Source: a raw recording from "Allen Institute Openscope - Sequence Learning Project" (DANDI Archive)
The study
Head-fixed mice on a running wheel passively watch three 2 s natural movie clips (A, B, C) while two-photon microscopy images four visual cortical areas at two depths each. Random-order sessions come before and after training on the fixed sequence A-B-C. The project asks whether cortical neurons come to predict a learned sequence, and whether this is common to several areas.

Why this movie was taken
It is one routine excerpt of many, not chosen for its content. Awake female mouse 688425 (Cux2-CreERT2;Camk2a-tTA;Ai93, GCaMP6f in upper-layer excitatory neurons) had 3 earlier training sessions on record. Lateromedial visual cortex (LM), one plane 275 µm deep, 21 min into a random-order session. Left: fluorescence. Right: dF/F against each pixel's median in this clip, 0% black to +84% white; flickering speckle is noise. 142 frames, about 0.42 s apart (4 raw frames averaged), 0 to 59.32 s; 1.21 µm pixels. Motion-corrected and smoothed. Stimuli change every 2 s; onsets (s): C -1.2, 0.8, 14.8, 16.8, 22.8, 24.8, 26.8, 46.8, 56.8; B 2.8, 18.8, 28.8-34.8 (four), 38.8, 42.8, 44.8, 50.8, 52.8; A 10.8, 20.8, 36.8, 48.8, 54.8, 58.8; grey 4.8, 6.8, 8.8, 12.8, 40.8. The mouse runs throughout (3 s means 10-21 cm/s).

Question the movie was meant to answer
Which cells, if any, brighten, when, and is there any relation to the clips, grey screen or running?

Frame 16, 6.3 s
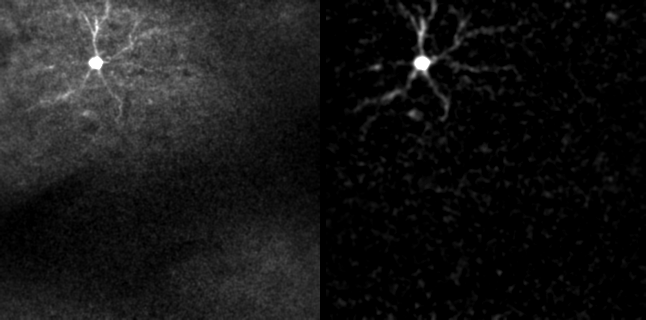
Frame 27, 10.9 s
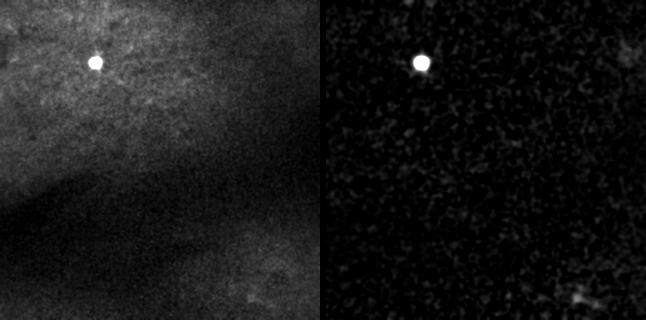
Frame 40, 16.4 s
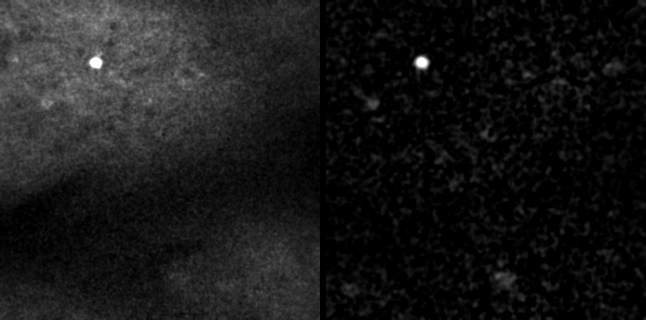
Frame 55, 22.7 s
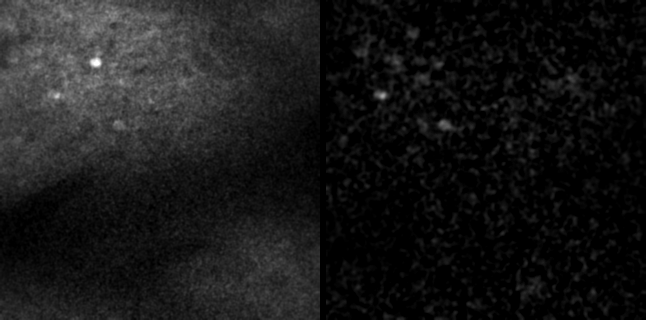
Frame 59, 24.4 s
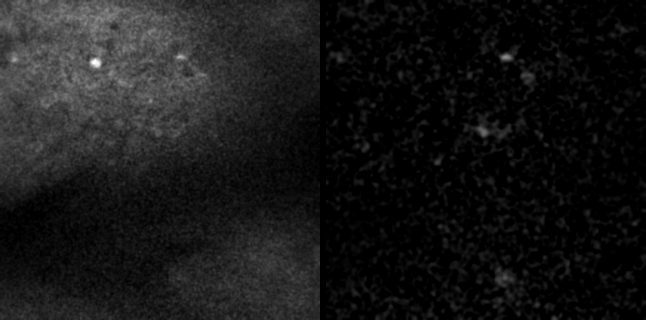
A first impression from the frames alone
One neuron bursts in or at the end of every grey period and in no clip. The large dendrite-filling bursts at 5.9-6.3, 7.2 and 8.8-9.3 s lie in grey. The reload at 14.7-15.1 s and the burst at 42.9 s straddle the end of a grey. No burst is seen away from grey in about 50 s of clips. Repeated bursts without a screen change argue against a pure onset response. Latency from grey onset is long and variable (about 1.1 s in the first grey, near 2 s in the other two), which suggests slow release from clip-driven suppression or build-up of drive, more than a fast luminance response. A response to the change from grey to clip remains possible for the two later events. The summary cites the same neuron brightening with grey a week earlier while the mouse was still.

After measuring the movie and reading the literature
One visual neuron fires around blank grey screens
In one-minute excerpts a week apart, one very bright neuron in a mouse's visual cortex made 8 of its 10 bursts during blank grey screens and the other 2 at the moment a clip replaced grey; why it does so was not tested, and grey-responsive cells are already known.

What cannot be settled comes first. The bursts were not tested against luminance-matched blanks, darkness, eye position or the rest of the session, so their cause is unknown. Four-frame averaging and an unknown time-label convention leave the two late bursts of the main movie undecided between end of grey and clip onset.

What is seen is one neuron. In this minute it bursts at 5.9-6.3, 7.15, 8.8-9.3, 14.7 (weak, rim z = 3.0) and 42.9 s. The display clips its soma for ten seconds, so I relied on an unsaturated rim and its dendrites; the tree fills with the soma at the first three and at 42.9 s, barely at 14.7 s. Three of five bursts are plainly in grey. The other two fit to within about 0.15 s of clip onset at 14.8 and 42.8 s. None lies in the body of the 26 clips.

A week earlier the same neuron bursts in 5 of 7 greys that begin in view, and in none of 23 clips. Tissue around the masked soma registers at the shift the soma itself shows, correlation about 0.6 against 0.33 for any other shift. Two small clip-time soma rises, z = 4.0 and 3.1, and a missed grey at 6.8 s count against strict selectivity. Main alone reaches only p = 0.032. Shifting both stimulus orders independently gives joint p = 0.001-0.002 at every label offset tried, for a cell chosen after the fact. The mouse ran in one movie and was still in the other, so running is not required.

The proposed mechanism is not supported. Slow release was inferred from latencies of 1.1 to 2 s, but a week earlier latency is 0.4-0.7 s in five of five responding greys, and the near-2 s events may be clip-onset responses. A pure clip-onset account also fails: no such burst followed grey at 10.8 s or at six such changes in the earlier movie. A pure OFF response is strained by bursts in the second and third consecutive greys.

My inference, about 70%, is an ordinary grey-preferring excitatory neuron, whether OFF, uniform-field or suppressed-by-contrast. I claim it for this cell only; most scorable cells in both fields had no grey share.

The returned record has no cell-level results and I found no dataset paper. PMC10849505 already reports grey-responsive V1 cells, some about 300 ms after grey onset and some ramping to its end, before training too. What is left as new is one LM case, with movie clips, followed over a week.

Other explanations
1. Clip-onset (grey-to-clip) response for the two late main bursts. For: both within about 0.15 s of the change. Against: main 2 of 3 such changes only (none at 10.8 s) and 0 of 6 in rec_16015292. About 45% for those two events; cannot explain the other 8.

2. Slow build-up or release during grey. For: 1.1 s in the first grey, near 2 s in the later two. Against: 0.4-0.7 s in 5 of 5 a week earlier. About 20%.

3. Chance. Main alone is weak (p = 0.032); joint p = 0.001-0.002, but the cell and hypothesis were picked after seeing this movie and the first reader already knew of the earlier one. About 4%.

4. Processing artefact. Four-frame averaging (0.42 s) and unknown label convention do create the in-grey versus at-clip-onset ambiguity. The fixed contrast clips the soma and hides amplitude. The dF/F panel was not used. None would make the arbor fill. Screen light: background is slightly lower, not higher, in grey in main. About 1%. A one-minute excerpt can exaggerate 'never in clips'; this is not removable here.

5. Running or arousal: mouse runs in main, still in rec_16015292, so running is not required; pupil, eye movement and blinks untested. About 7%.

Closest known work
Nearest: PMC10849505 (opened, passages by keyword). Same: mouse L2/3 two-photon imaging with sequence learning; 'gray responsive' cells; one subpopulation active about 300 ms after grey onset, another ramping to the end of an 800 ms grey, present before training. Differs: V1, gratings, fixed grey timing, cells not tracked across days. Left as new: one LM cell, with 2 s movie clips in random order, followed over a week.

PMC8397766 (opened, passages). Same: 2 s movie segments with grey gaps, chronic imaging. Differs: V1, drift of stimulus responses; passages read do not analyse grey-driven cells.

PMC5946730 (opened, passages). Same: grey-screen activity in mouse V1 cell types. Differs: grey is baseline; its model assumes Pyr cells are not suppressed by stimuli.

Not opened (abstracts or openings only): PMC8397750 (movie stability over weeks), PMC12094227 (ramping between images), PMC5289925 (two-week stability of contextual modulation), PMC4712148 (LGN receptive fields).

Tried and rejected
- Light leak as cause and as a clock: broad R2 curves, slightly lower signal in grey in main. No use as a clock.
- Frame-time calibration from an A-locked cell in rec_16015354: onsets 0.26-0.53 s after A, too slow and variable to fix whether labels mark frame start or centre.
- Kernel fits for the overlapping early bursts were poor; raw frame times used.
- Other grey-only cells: few; some hits (x96, y33 main) are this neuron's dendrites. x59, y57 in rec_16015354 and x280, y9 in rec_16015174 are uninspected candidates.
- Population rise in grey: event rate was higher in grey in both movies (main 0.0166 v 0.0098, rec_16015292 0.0348 v 0.0120), but these include the bright neuron's processes; slot scoring with its surround excluded showed no excess (mean share 0.15 and 0.15 against slot fractions 0.16 and 0.26).
- 8.4 s in the missed grey of rec_16015292: one frame, soma +140; not counted.
- My first draft gave 22 clip slots and 6 greys beginning in view for rec_16015292; the correct numbers are 23 and 7.

